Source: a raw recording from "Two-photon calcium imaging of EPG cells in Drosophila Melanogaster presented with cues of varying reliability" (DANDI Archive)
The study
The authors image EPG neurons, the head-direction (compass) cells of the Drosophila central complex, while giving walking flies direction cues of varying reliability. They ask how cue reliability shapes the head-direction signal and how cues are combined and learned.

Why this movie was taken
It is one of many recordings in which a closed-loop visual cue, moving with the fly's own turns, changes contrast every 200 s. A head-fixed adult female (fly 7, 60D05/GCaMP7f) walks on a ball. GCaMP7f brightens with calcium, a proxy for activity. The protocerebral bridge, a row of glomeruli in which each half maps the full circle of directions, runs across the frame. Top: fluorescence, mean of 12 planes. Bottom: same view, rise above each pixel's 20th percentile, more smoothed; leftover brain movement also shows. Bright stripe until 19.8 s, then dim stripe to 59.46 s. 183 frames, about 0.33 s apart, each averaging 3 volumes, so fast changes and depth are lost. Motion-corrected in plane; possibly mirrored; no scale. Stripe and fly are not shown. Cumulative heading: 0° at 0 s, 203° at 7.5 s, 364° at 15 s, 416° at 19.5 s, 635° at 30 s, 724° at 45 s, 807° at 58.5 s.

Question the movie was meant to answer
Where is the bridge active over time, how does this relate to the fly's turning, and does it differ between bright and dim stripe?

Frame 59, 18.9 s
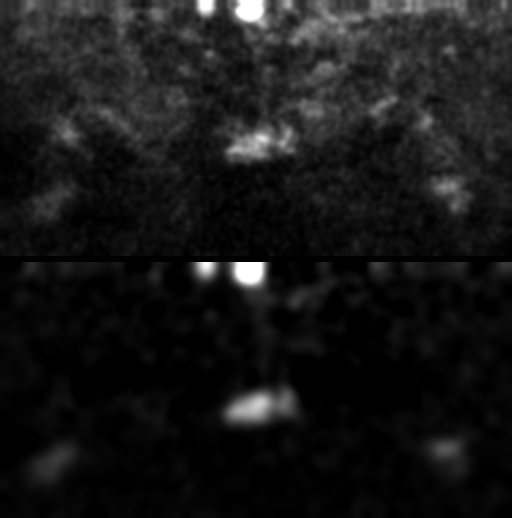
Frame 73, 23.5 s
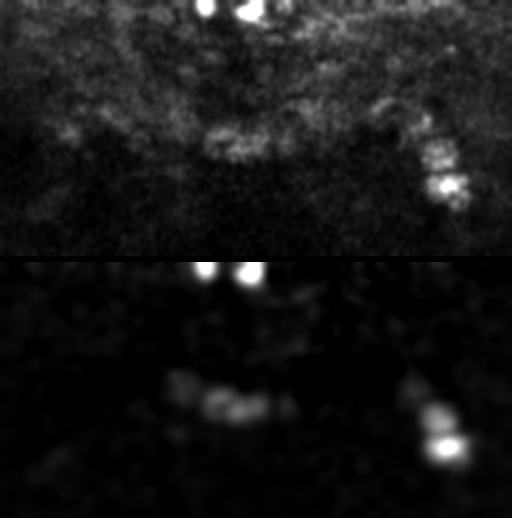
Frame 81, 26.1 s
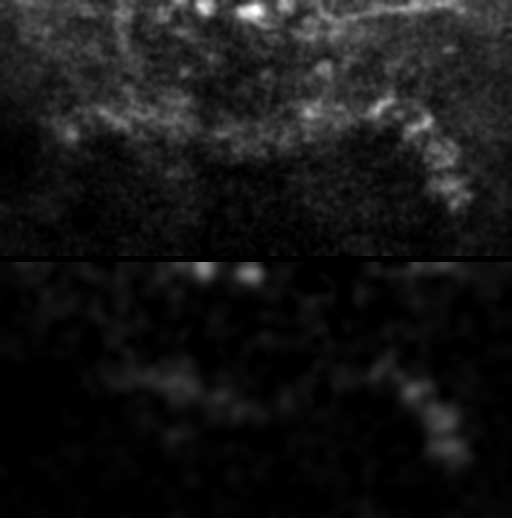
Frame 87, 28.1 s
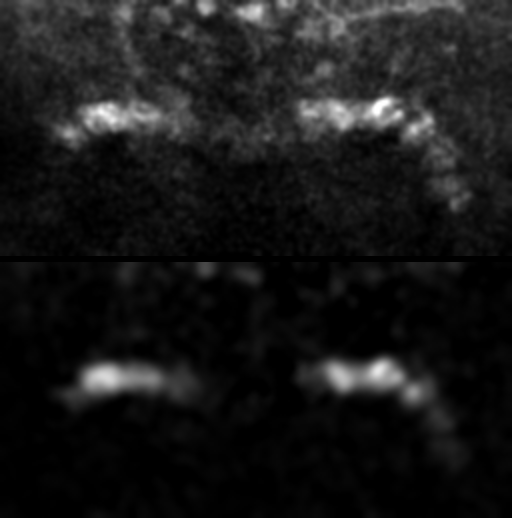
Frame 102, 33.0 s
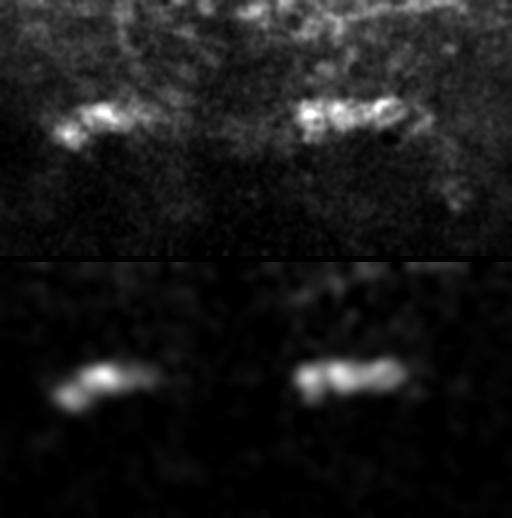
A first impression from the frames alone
Bump nearly collapses, then new activity appears farther along before the old activity has gone. Both copies fade to a weak, broad trace by 26.1 s. At 27.1 s faint activity extends from the lateral tip to about the fifth glomerulus, and by 28.1 s a strong bump sits in the fourth and fifth. A stable attractor pushed by PEN input should translate with its shape kept. Here a flattened profile regains contrast at a new place, which could be a refill or jump as much as a sweep. The fly turns 94° between 27.0 and 28.5 s, so a fast sweep smeared by averaging three volumes also fits. The collapse itself coincides with slowed and reversing turning, and walking may have stopped.

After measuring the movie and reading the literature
Fly compass signal dims, then sweeps on
In one fly the compass signal faded to about a third of its usual strength for two seconds, then recovered while sliding through the in-between directions as the fly turned, rather than vanishing and reappearing elsewhere.

Untested first: single volumes, single planes and the fly's forward speed are not in the files, so the cause of this event cannot be established. Also, a rule I looked for, that dips precede large turns, failed once the events that suggested it were removed (4 of 19 turns against 3.0 expected).

EPG neurons represent heading as one bump of activity, copied in each half of the protocerebral bridge. Between 24 and 28 s this bump nearly vanishes and then returns farther along. The collapse is real: fitted amplitude falls from 1.21 at frame 74 to 0.35 at frame 81, the lowest of 183 frames, and is 1.02 by frame 88. Background tissue keeps its brightness and pattern, although raw mean bridge signal is not unusual for the clip.

The jump reading did not hold in this event. The bump's centre follows ball heading, in each half separately. Because two bumps trading strength would also shift the centre, I compared fit quality. One moving bump beats two fixed bumps in 6 of 6 frames and in each half alone, with error ratios of 2.1-2.4. Simulated jumps with calcium lag and frame averaging give below 0.9; simulated sweeps cover the measured value. Against this, a jump with nearly complete carry-over fits two frames equally well, and mixtures of real profiles lose only slightly.

Could the movie's preparation have made it? Averaging three volumes smears about 21 degrees per frame, too little for the collapse, and the dip precedes the turn. Lag and averaging do broaden frames 84-86. Averaging 12 planes hides depth, so axial movement is unlikely rather than excluded. A one-minute excerpt gives few events and sets the baselines.

One of five other movies, rec_15981910, repeats the form twice. The sweep wins clearly at 51 s (6 of 6 frames) but not at 28 s (4 of 6). Over six movies, 3 of 14 low-amplitude spells combine collapse with a large matching shift; bump and heading shifts agree within 30 degrees in 5 of 13 computable spells. In rec_15981905 a dip with a 129 degree turn moved the bump 36 degrees. In the main movie a second dip at 49 s sent the offset to -72 degrees without a turn. All three matching events occur under a dim stripe, so cue strength may contribute.

My reading is a passing loss of bump strength followed by ordinary movement of the bump. Turn speed alone is too weak by published slopes (PMC5440168). In the passages read, the source paper does not describe such collapses. With network gain known in mice, this is a new example of a known kind. The ring attractor is not contradicted.

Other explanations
1. Jump or refill. For: carry-over fits of f84 and f87; ambiguous 28 s event in rec_15981910. Against: 6 of 6 frames and both halves, with lagged simulations; glomerulus 14 rises then falls as if passed over, 0.43-0.46, 0.61, 0.31-0.41. About 12%. A jump finished inside one 0.33 s frame between close positions cannot be seen.

2. Smear from a fast turn averaged over three volumes. Against: about 21 deg per frame against a bump over 100 deg wide; the dip precedes the turn; an 81 deg turn at 4.5-6.0 s has at least 1.45 times median amplitude. Under 5% for the collapse, but lag and averaging do contribute to the broad profile in f84-86.

3. Axial movement or focus. Against: steady background and tissue pattern. About 3%; planes were averaged, so not fully testable.

4. Dim stripe as cause or permissive condition. For: 6 s into the dim block; all 3 collapse-and-shift events occur under a dim stripe; the paper reports wider bumps with dim cues; at the same bridge arc amplitude was high under the bright stripe. Against as sole cause: amplitude returns to about 1.0 with the same dim stripe. About 40% as a contributor.

5. Slow turning alone. Published slope is about 0.3% per deg/s (PMC5440168), predicting under 20%, not 65%. For: amplitude correlates with turn speed in this movie (0.49), though -0.06 to 0.52 in others. Unlikely alone.

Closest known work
Nearest: PMC5440168 (opened, passages), fly E-PG and P-EN imaging. Same: E-PG amplitude varies with angular velocity, bump about 100 deg wide. Differs: small graded effect, width constant, no collapse in the passages read.

PMC10060160 (opened, passages), mouse head-direction cells. Same: a 'network gain' dimension apart from direction, related to realignment speed. Differs: mammal, cue shifts.

PMC9729112 (opened, passages): ExR2 dopamine cells scale with rotational speed and their activation raises EPG bump amplitude. Differs: imposed activation.

PMC12321575 (source, opened, passages): cue-dependent width and amplitude.

Left as new: only the single-event description of a two-thirds collapse followed by a sweep on heading, with two partial repeats.

From memory, leads only: Kim et al. 2017 (jump versus flow) and Seelig & Jayaraman 2015; not found as open papers.

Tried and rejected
- Pre-turn dip rule: vanished when the discovery events were left out.
- Deconvolution: gradual centre at 0.35-0.6 s, too noisy at 1.0-1.7 s.
- Half-rise times: glomeruli 4, 12 and 13 all near 27.8 s and 5 at 27.3 s; too coarse.
- Turn speed as general explanation of amplitude.
- Earlier argument that dim-stripe repeats speak against a dim-stripe cause: withdrawn, since all 3 are under a dim stripe.
- Could not run: unaveraged volumes, single planes, forward/sideways ball speed.
- rec_15981921 (offset vector strength 0.19) and rec_15982020 (R2 about 0.4-0.5 in low spells) unsuitable for the jump test.

